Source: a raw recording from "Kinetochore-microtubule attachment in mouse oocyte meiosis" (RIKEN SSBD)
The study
The authors ask how the stability of attachments between kinetochores and spindle microtubules is controlled over meiosis I in mouse oocytes, examining Aurora B/C kinases, PP2A-B56 phosphatase, Cdk1 and the kinetochore protein BubR1.

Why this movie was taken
It is one of a set of oocytes expressing mEGFP-BubR1, either wild type or a mutant (the archive names 3A). Which one this oocyte had is not recorded; the file name reads "BubR1-CAD", which the record does not explain. Left panel: confocal fluorescence, maximum projection of 17 planes 1.5 µm apart; green is mEGFP-BubR1, magenta is H2B-mCherry (chromosomes). Right panel: transmitted light, middle plane only. Field 30 µm, 0.068 µm per pixel. 65 frames about 15 min apart, 0 to 958.5 min; 15 are missing and black. The stage at the first frame is not recorded. Whole-field jumps are probably re-centring. Images are smoothed, gamma 0.8, with one fixed contrast per channel; a weak channel can show mostly background, and bleaching is uncorrected. The projection hides depth. The recording was not chosen for its content and may be uneventful.

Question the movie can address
Where is the BubR1 signal relative to the chromosomes, and how do both change over time?

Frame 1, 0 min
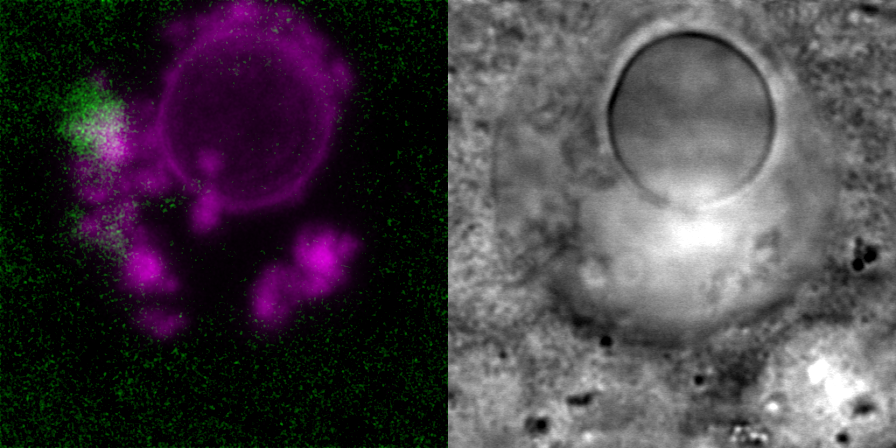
This is a fully grown mouse oocyte in prophase I arrest, with its nucleus, the germinal vesicle, still intact: transmitted light shows a smooth nuclear outline a little over 20 µm across against granular cytoplasm, enclosing a single large round nucleolus. H2B-mCherry marks chromatin wrapped around the nucleolus and in separate clumps toward the nuclear edge. A chromatin ring around the nucleolus is, from other work, typical of oocytes competent to resume meiosis.

On resumption, rising Cdk1 activity normally breaks down the envelope, bivalents condense, and a spindle assembles without centrosomes. Kinetochores then capture microtubules; Aurora B/C destabilizes attachments, while BubR1 recruits PP2A-B56 to oppose it and also serves the spindle checkpoint. The experiment asks whether BubR1, wild type or mutant, reaches kinetochores and how chromosomes fare.

Here mEGFP-BubR1 is faint and speckled in the cytoplasm and lower still across much of the nucleus, suggesting that most is kept out. The exceptions are a strong patch and a weaker one projected over chromatin at one side of the nucleus. They are more probably cytoplasmic accumulations lying against or over the envelope than clustered centromeres holding BubR1 early, because two sister oocytes of this set carry similar patches out in the cytoplasm, clear of chromatin. No individual chromosomes or kinetochores are resolved yet.

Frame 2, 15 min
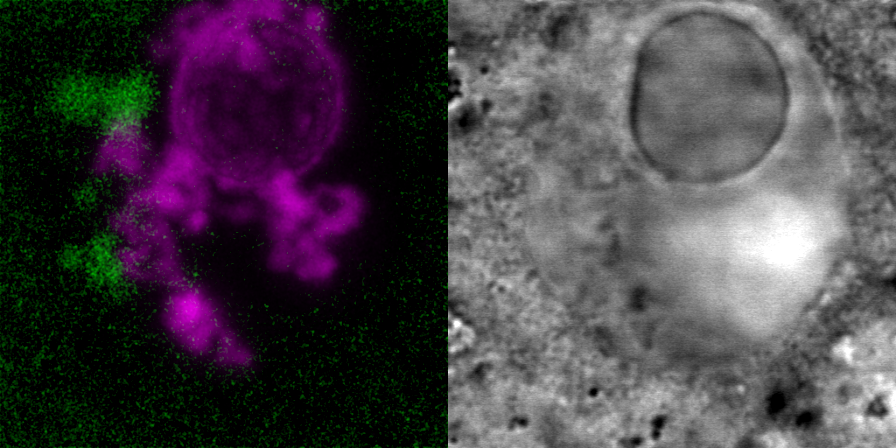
The oocyte is probably approaching germinal vesicle breakdown. Its nuclear outline has become uneven, and the nucleolus, previously almost circular, is now flattened along one side with a less crisp rim. The chromatin is also rearranging: the smooth H2B-mCherry shell around the nucleolus looks lumpier, and the separate clumps are becoming knotted strands and loops. Early condensation as Cdk1 activity rises would explain this, although nuclear rotation or a shift in focus could account for part of the new shape. Individual bivalents cannot yet be resolved.

The envelope probably still acts as a barrier, because the spaces between chromatin remain low in mEGFP-BubR1 compared with the cytoplasm. Both BubR1 patches persist but now lie mostly beside the chromatin, near the nuclear edge, with little overlap. This weakens the earlier idea of clustered centromeres and favours accumulations at or outside the envelope, perhaps perinuclear aggregates; the markers cannot identify them. Kinetochore loading is not yet visible.

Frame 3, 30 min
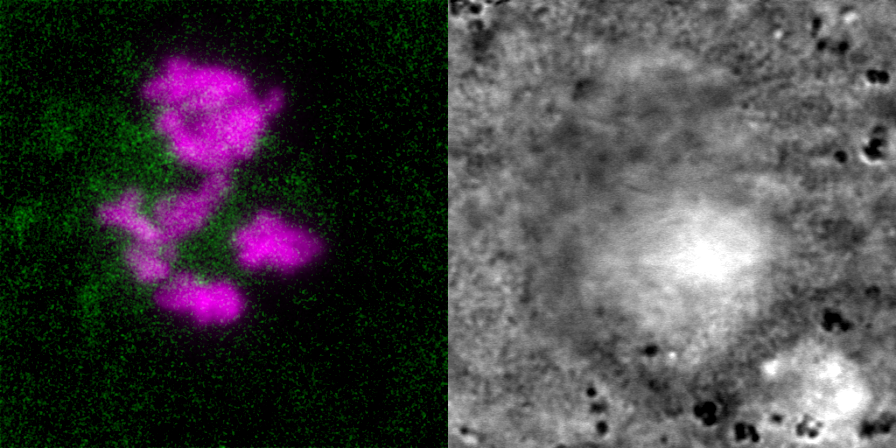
The oocyte has broken down its germinal vesicle within this interval, committing to meiosis I. Both the nuclear outline and the large nucleolus are gone from transmitted light, leaving a clearer area without a sharp border. High Cdk1 activity normally drives this by disassembling lamina, pores and nucleolus together.

The chromatin has condensed strongly: the looped strands and perinucleolar shell have become a few dense, bright H2B-mCherry masses. The largest is a thick ring with a small central gap, probably chromatin that collapsed inward as the nucleolus dissolved. Each mass probably holds several bivalents, still unresolved.

The two compact mEGFP-BubR1 patches have given way to a weak haze around and between the masses, stronger on one side. Loss of the barrier would let cytoplasmic BubR1 mix in, and the patches may have dispersed. Faint signal overlaps some chromatin, but without discrete foci; kinetochore loading cannot be claimed, since projection or H2B-mCherry bleed-through could produce it.

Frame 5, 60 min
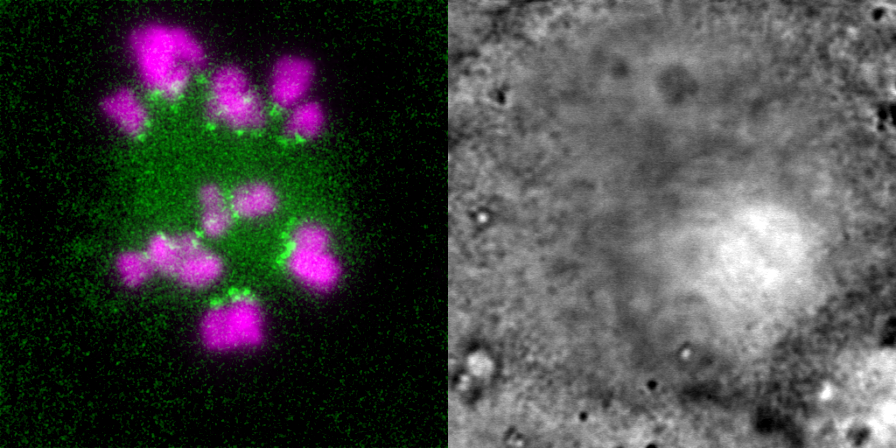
The oocyte has entered prometaphase, and BubR1 is now on what are very probably kinetochores. Discrete mEGFP-BubR1 foci appeared by 45 min, within about 15 min of envelope breakdown, and are sharper now. They sit at chromatin edges rather than where H2B-mCherry is brightest, which argues against bleed-through. Known recruitment runs through Mps1 phosphorylation of KNL1 and Bub1, favoured at unattached or weakly attached kinetochores. Loading alone does not separate wild type from mutant.

The condensed masses have meanwhile resolved into about ten smaller clumps, probably one to several bivalents each, spread around a shared central region. Most foci face that region while chromatin bulk points outward, as expected if microtubules engage the near-terminal mouse centromeres and push arms outward. A diffuse BubR1 pool has also strengthened there by 60 min, perhaps marking the nascent spindle or an organelle-poor zone; microtubules are unlabelled. Chromosomes are not yet aligned, and attachment state cannot be read.

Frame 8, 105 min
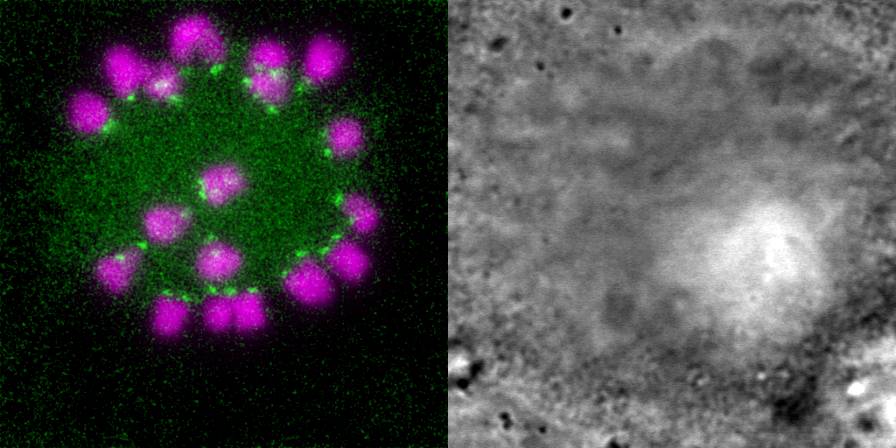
The oocyte is separating its bivalents from one another, an early prometaphase step. The roughly ten H2B-mCherry clumps have opened progressively into about 18 rounded bodies, close to the 20 bivalents expected in mouse, so most are now probably single. They enclose a broader, rounder region, up from about 16 to 21 µm across its narrower axis.

In other mouse oocytes, a growing microtubule ball carries chromosomes outward over its surface and later gathers them into a belt around its middle. The same process probably acts here, but microtubules are unlabelled. The few bodies still inside the ring may lie on the near or far surface, hidden by projection.

mEGFP-BubR1 stays on kinetochores, mostly facing the shared centre. The clustered foci have spread apart with their bivalents but keep their brightness above the surroundings, whereas the diffuse central pool is about 40% weaker than at 60 min. A similar amount of diffuse protein spread through a larger region would do this, and uniform bleaching fits poorly because the foci do not dim. Steady foci imply that kinetochores still recruit BubR1, as expected early, but they do not measure attachment stability. No metaphase plate has formed.

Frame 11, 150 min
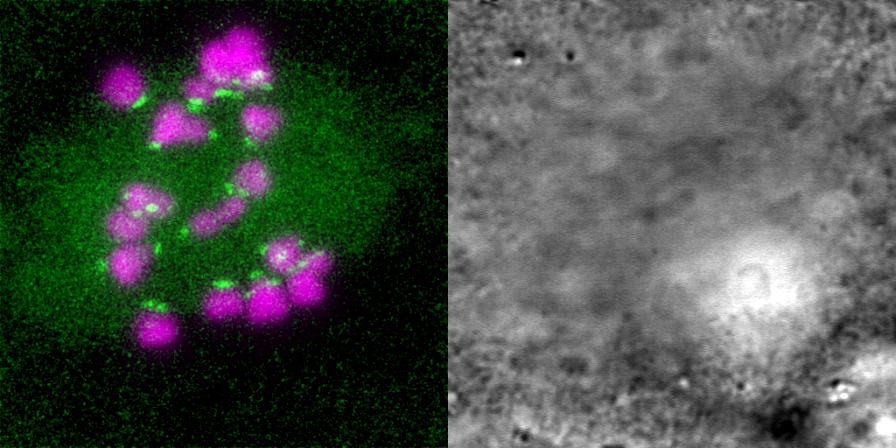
The oocyte appears to be making its spindle bipolar, and its chromosomes are moving from a surrounding ring toward a belt. The H2B-mCherry bodies shrink from about 21 to 16 µm along one axis but stay about 22 µm across the other. They leave the two opposite sides progressively, most clearly from 135 min. The diffuse mEGFP-BubR1 zone meanwhile lengthens along the narrowing axis and now protrudes beyond the chromosomes on both sides. An elongating microtubule ball would do this, with motors such as kinesin-5 pushing poles apart in other oocytes, but microtubules are unlabelled. The timing, about two hours after envelope breakdown, is within the usual range: stable bipolarity takes 3.4 ± 1.3 h in other mouse oocytes (PMC7253481).

One bivalent near the middle now looks stretched roughly along the presumed spindle axis, with BubR1 foci near both ends, so it may be bi-oriented under tension; two overlapping bivalents could mimic this. Most kinetochores still face inward and keep BubR1 foci as bright as at 105 min, and the diffuse pool between the chromosomes has recovered. Kinetochores are therefore not yet visibly losing BubR1 as the spindle elongates. The belt remains loose, with no tight metaphase plate.

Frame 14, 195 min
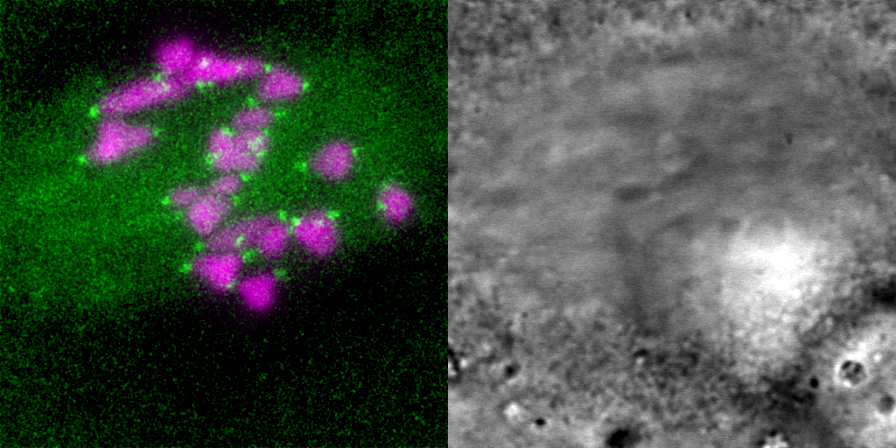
The oocyte is shifting its bivalents from kinetochores-inward to kinetochores-outward, the geometry expected as homologues engage opposite poles. By 165 min two bivalents on one side carried mEGFP-BubR1 foci at opposite ends, and by 195 min several more do. Some are drawn out along the presumed spindle axis, strengthening the earlier suggestion of tension, although overlapping bivalents may exaggerate length.

The spindle probably continues to elongate: the diffuse BubR1 zone is now a slanted, elongated band, and transmitted light shows faint streaks roughly along it, consistent with microtubule bundles.

Congression is incomplete. The chromosomes form a loose, uneven belt, and two bivalents lie about 7 and 11 µm to one side. The nearer has foci at both ends, so being off the belt need not mean lacking bi-orientation. BubR1 persists on stretched bivalents, often as smaller foci. Separation of clustered kinetochores could explain that as well as BubR1 loss, so attachment stability remains unread.

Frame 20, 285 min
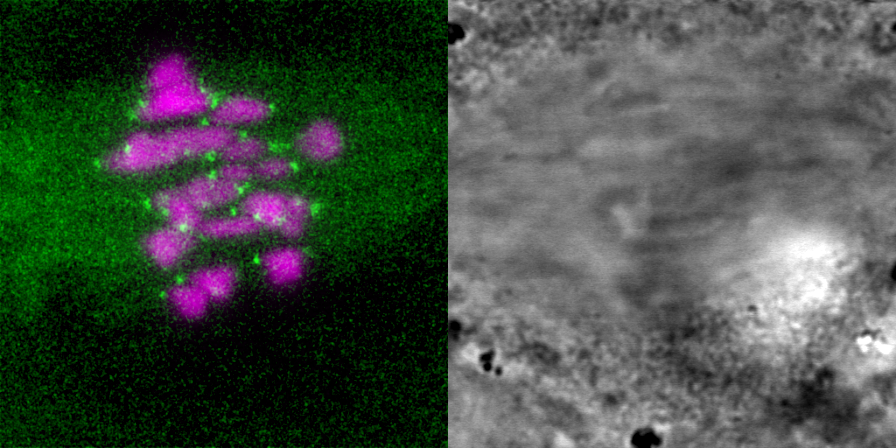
The oocyte is drawing its bivalents back toward the spindle equator, but unevenly. One bivalent first made an excursion, reaching about 14 µm from the belt at 210 min; by 225 min none lay that far out, though its return cannot be traced individually. The H2B-mCherry spread along the spindle axis peaked near 24 µm with that excursion, was about 20 µm at 225-240 min, then fell to about 15-16 µm by 270 min, while the width across the axis hardly changed. This is axial congression, probably through kinetochore pulling balanced by arm-ejection forces.

Many bivalents now lie elongated and parallel, with mEGFP-BubR1 foci at opposite ends, which supports widespread bi-orientation. The diffuse BubR1 band and transmitted-light streaks share this axis, consistent with an organized bipolar spindle. A rounded bivalent remains about 7 µm off the belt without clear paired foci; it may be poorly oriented or viewed end-on.

BubR1 persists on many kinetochores despite apparent stretching, with little change in the brightness of the foci, so these attachments may still be maturing. The plate is still loose, and no homologues have separated.

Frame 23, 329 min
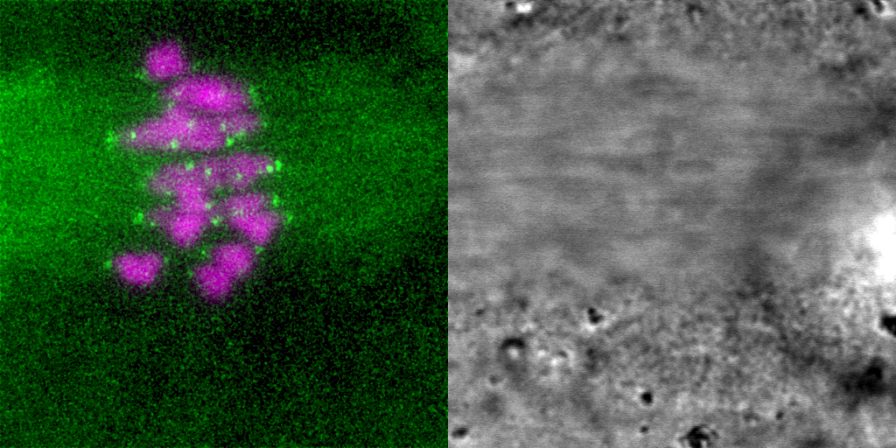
The oocyte is gathering its bivalents into a recognisable, still imperfect metaphase plate. The H2B-mCherry spread along the spindle axis narrows from about 16 to 14 µm by 300 min and to about 11-12 µm by 329 min, while the belt's width stays near 17-18 µm, so congression remains mainly axial. The rounded outlier is closer to the belt by 300 min, and no bivalent is isolated there at 329 min. It probably gained balanced attachments to both poles, although its kinetochores cannot be followed individually.

mEGFP-BubR1 foci now sit largely along both pole-facing edges, consistent with bi-orientation. Fewer foci stand out, suggesting some BubR1 loss as attachments mature, but crowding and a brighter surrounding pool could hide weak ones. That diffuse band has strengthened, especially on one side; BubR1 transported off kinetochores may contribute, but this is a guess. Several compact bivalents still lie at the plate's ends, and no homologues have separated.

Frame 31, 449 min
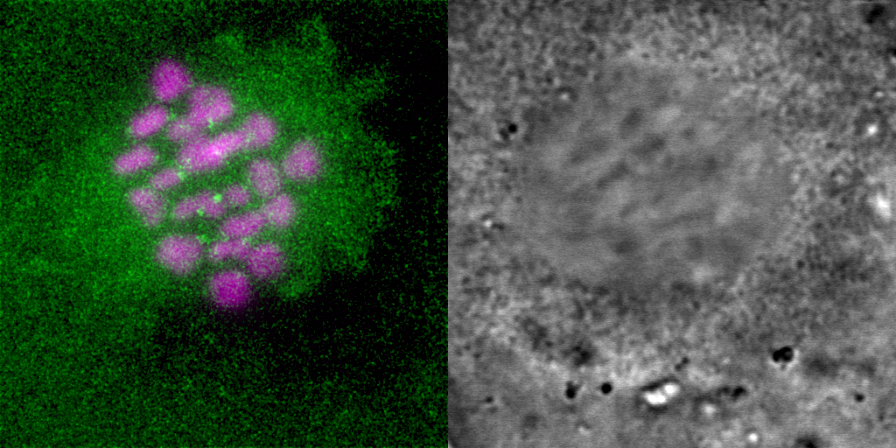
The oocyte has tightened its metaphase plate, and its spindle has then probably tipped toward the viewer while beginning to turn. The bivalents first spread slightly to about 13-14 µm along the spindle axis at 344 min, then gather into about 9-10 µm at 404 min, the tightest so far. By 434-449 min about 18-20 separate H2B-mCherry bodies cover roughly 14 by 17 µm. This is probably an oblique, partly end-on view of the plate rather than lost alignment, because the long clear zone in transmitted light also becomes a rounded area about 18 µm wide, and the stretched bivalents and spindle streaks have together swung some 20-30° from their earlier axis. Spindle rotation or a rolling oocyte could do this; spindle shortening with plate loosening is less likely but not excluded. The count still fits intact bivalents, so nothing indicates anaphase.

mEGFP-BubR1 foci stay plentiful at 404 min but are few, mostly central, by 449 min, standing about a third less above their surroundings. That could be removal as attachments mature, though the changed orientation, a brighter diffuse pool around the chromosomes and the dimming of some of them, possibly from depth, make the loss uncertain. The diffuse BubR1 zone now has a ragged border, perhaps where spindle meets organelles.

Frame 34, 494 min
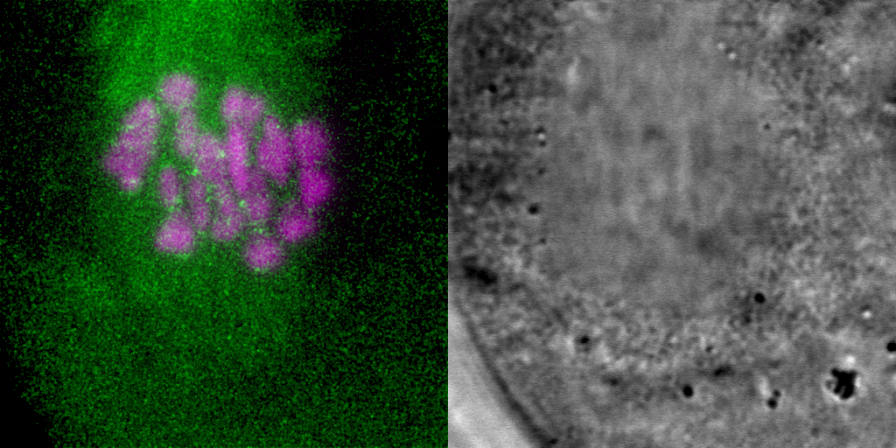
The oocyte remains in metaphase I with its homologues still joined, and its spindle has turned roughly 65° within the image plane. The elongated bivalents, the diffuse mEGFP-BubR1 zone and the streaks in transmitted light swing together, the bivalents already about two thirds of the way by 479 min. Either the spindle or the whole oocyte may have rotated; the cell edge now visible could reflect rolling or re-centring, so cortical migration cannot be claimed.

The clear zone is elongated again, suggesting a flatter spindle, yet H2B-mCherry still spans about 13 µm along its axis and 15 µm across. Residual tilt is enough to explain this, because a disc-like plate seen obliquely projects broadly, and the unequal brightness of the BubR1 zone on its two sides would fit one spindle end lying deeper than the other. Some real loosening cannot be excluded from this view.

BubR1 persists as small, weak foci between and at the ends of some bivalents. Partial removal from maturing attachments fits, as do bleaching and depth. Nearly eight hours after envelope breakdown, there is no sign of anaphase; checkpoint state cannot be read from these foci.

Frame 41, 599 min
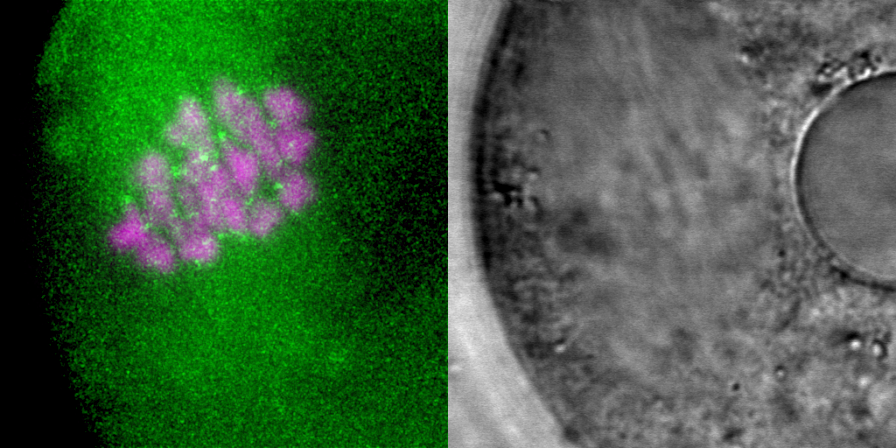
The oocyte holds its homologues together in a tight metaphase plate while the spindle, or the whole oocyte, keeps shifting its orientation. Its axis turns a further 20° or so by 509 min, and the bivalents now appear nearly edge-on, about 7 µm thick and 16 µm wide, the narrowest plate so far. Such compaction within 15 min is best explained by viewing angle. The spread to about 11 µm by 599 min is probably tilt again.

The edge-on view also shows that kinetochores have not shed all their BubR1: at 509-524 min, small mEGFP-BubR1 foci line both pole-facing edges, strong support for bi-orientation. The sparse foci at 449 min were therefore partly an effect of orientation. Even so, the foci stand about a quarter to a third less above their surroundings than at 404 min, while the chromosomes' own label is only about a tenth dimmer, so partial loss of kinetochore BubR1 now looks likely. Retained BubR1 could still recruit PP2A-B56, but neither that nor checkpoint activity is measured, and in other oocytes BubR1 can support attachments without sitting at kinetochores (PMC7072534).

A large smooth-walled body, probably a droplet of injected oil, enters view nearby, consistent with rolling or re-centring; sister oocytes contain similar ones from the start. Anaphase has not begun about 9.5 hours after envelope breakdown, past the 7-9 h reported for other mouse oocytes (PMC6168559).

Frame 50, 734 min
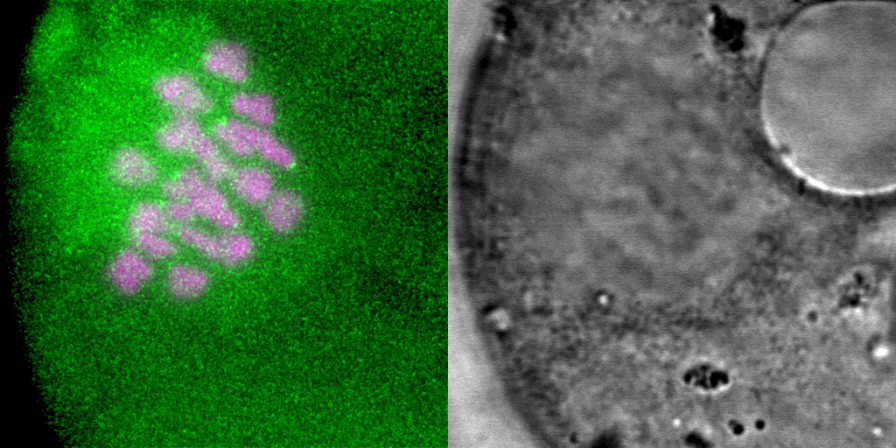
The oocyte stays in metaphase I with its bivalents intact while its spindle swings toward the cortex. The drawn-out bivalents turn by about 40° from 599 min, mostly after 659 min, and the faint streaks in transmitted light follow. The axis, which lay about 60° from the line to the nearest cell edge, is now within about 30° of it. Turning one end toward the cortex would suit polar body formation, but rolling of the oocyte could contribute, and the chromosomes stay about 12-14 µm from the visible edge, so no approach is evident.

About 18 H2B-mCherry bodies are countable at 734 min, with no two groups moving apart, so homologues have not visibly separated. They cover roughly 13 by 17-18 µm. An oblique view of the plate probably explains much of this, though real loosening during a long metaphase remains possible. Central bivalents are drawn out in parallel, clearest at 644-689 min, suggesting that poleward tension persists.

mEGFP-BubR1 foci are still detectable at 689 min, but at 734 min hardly rise above the grain of the diffuse pool. That pool has brightened, and the chromosomes have not dimmed, so kinetochore enrichment relative to the pool has probably fallen. The pool remains much stronger on the cortical side, probably in the half-spindle facing the cortex.

Nearly 12 hours after envelope breakdown, anaphase is late: other mouse oocytes begin it at 7-9 h (PMC6168559). Persistent checkpoint signalling or the expressed BubR1 could delay it. Imaging stress alone is less likely, since two sister oocytes in this set had separated homologues by 389 and 464 min.

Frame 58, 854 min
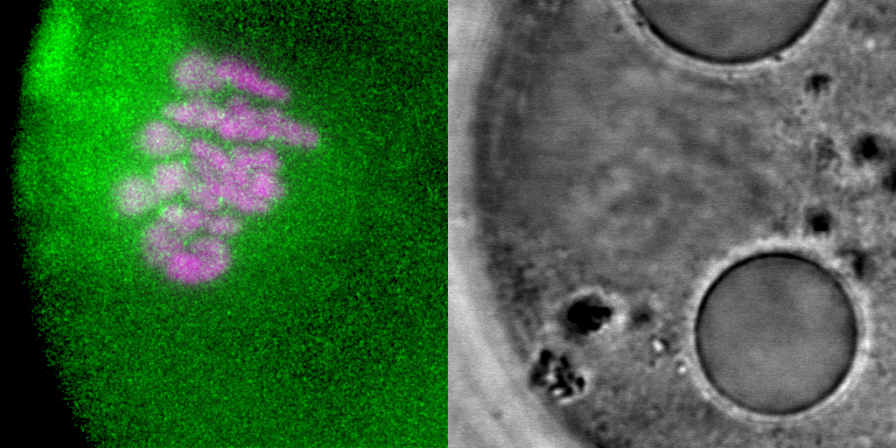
The oocyte is still in metaphase I with its homologues joined, nearly 14 hours after envelope breakdown, and its spindle now points almost straight at the nearby cortex. The drawn-out bivalents have turned another 10-15°, to within roughly 10-30° of the line to the cell edge, but the chromosomes remain about 13-14 µm from that edge. The spindle has therefore changed orientation without coming measurably closer, as far as this projection can show; in other mouse oocytes it reaches the cortex before anaphase (PMC6168559).

The H2B-mCherry bodies cover about 14 by 16 µm, and no two sets move apart. More bivalents at one end of the group look drawn out, from 794 min onward. They run roughly parallel, with one narrow body about 6 µm long and a longer chain that probably contains several overlapping bivalents. This fits sustained poleward pulling without loss of the links between homologues, although a change in tilt could also reveal their length.

Only a few weak mEGFP-BubR1 foci remain, clearest at 794 min, as expected if most kinetochores now hold little more BubR1 than the surrounding pool. That pool stays strongest toward the cortex, while an intense cortical patch varies between frames and shows no clear trend.

A second smooth round body, probably also injected oil, enters and moves closer to the spindle, consistent with continued rolling or internal rearrangement. The prolonged metaphase strengthens the case for delayed or blocked anaphase, but its cause remains unknown.

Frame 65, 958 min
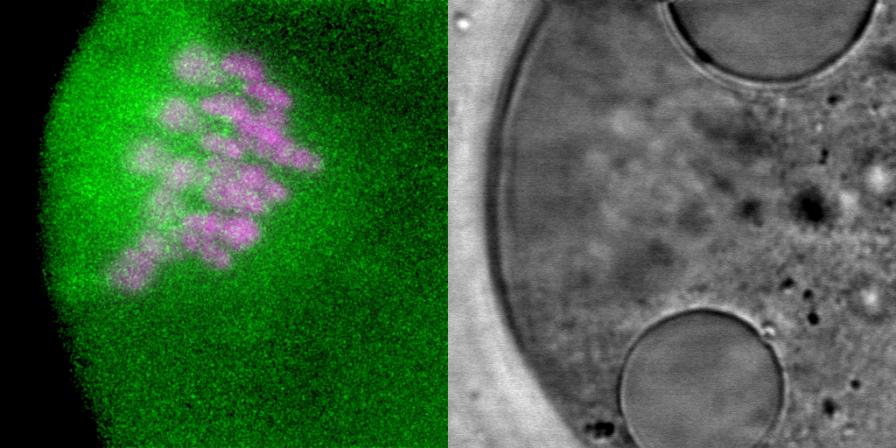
The oocyte ends the recording still in metaphase I, about 15.5 hours after envelope breakdown, with no homologue separation or polar body in view. Its spindle still points toward the cortex, with the chromosomes about 12 µm from the cell edge. About 18-20 H2B-mCherry bodies remain, and the paler, rounder row nearest the cortex is not a segregated set: total number has not doubled and no clear gap opens. Those bivalents probably lie deeper or are less stretched. Inner ones remain drawn out in parallel, clearest at 869-884 min, consistent with continued poleward tension.

Between 929 and 958 min, one bivalent at the plate's edge shifts about 3 µm toward the cortex while its neighbours hardly move, and it or an overlapping pair now projects obliquely from the group. Its kinetochores may have lost balanced pulling, but spindle tilt could also do this.

mEGFP-BubR1 foci can scarcely be told from the grain of the diffuse pool at 929-958 min, so any BubR1 left on kinetochores is close to the level around them. The intense cortical patch has faded into a broad subcortical pool. The arrest's cause, and whether this BubR1 is wild type or mutant, stays unresolved.

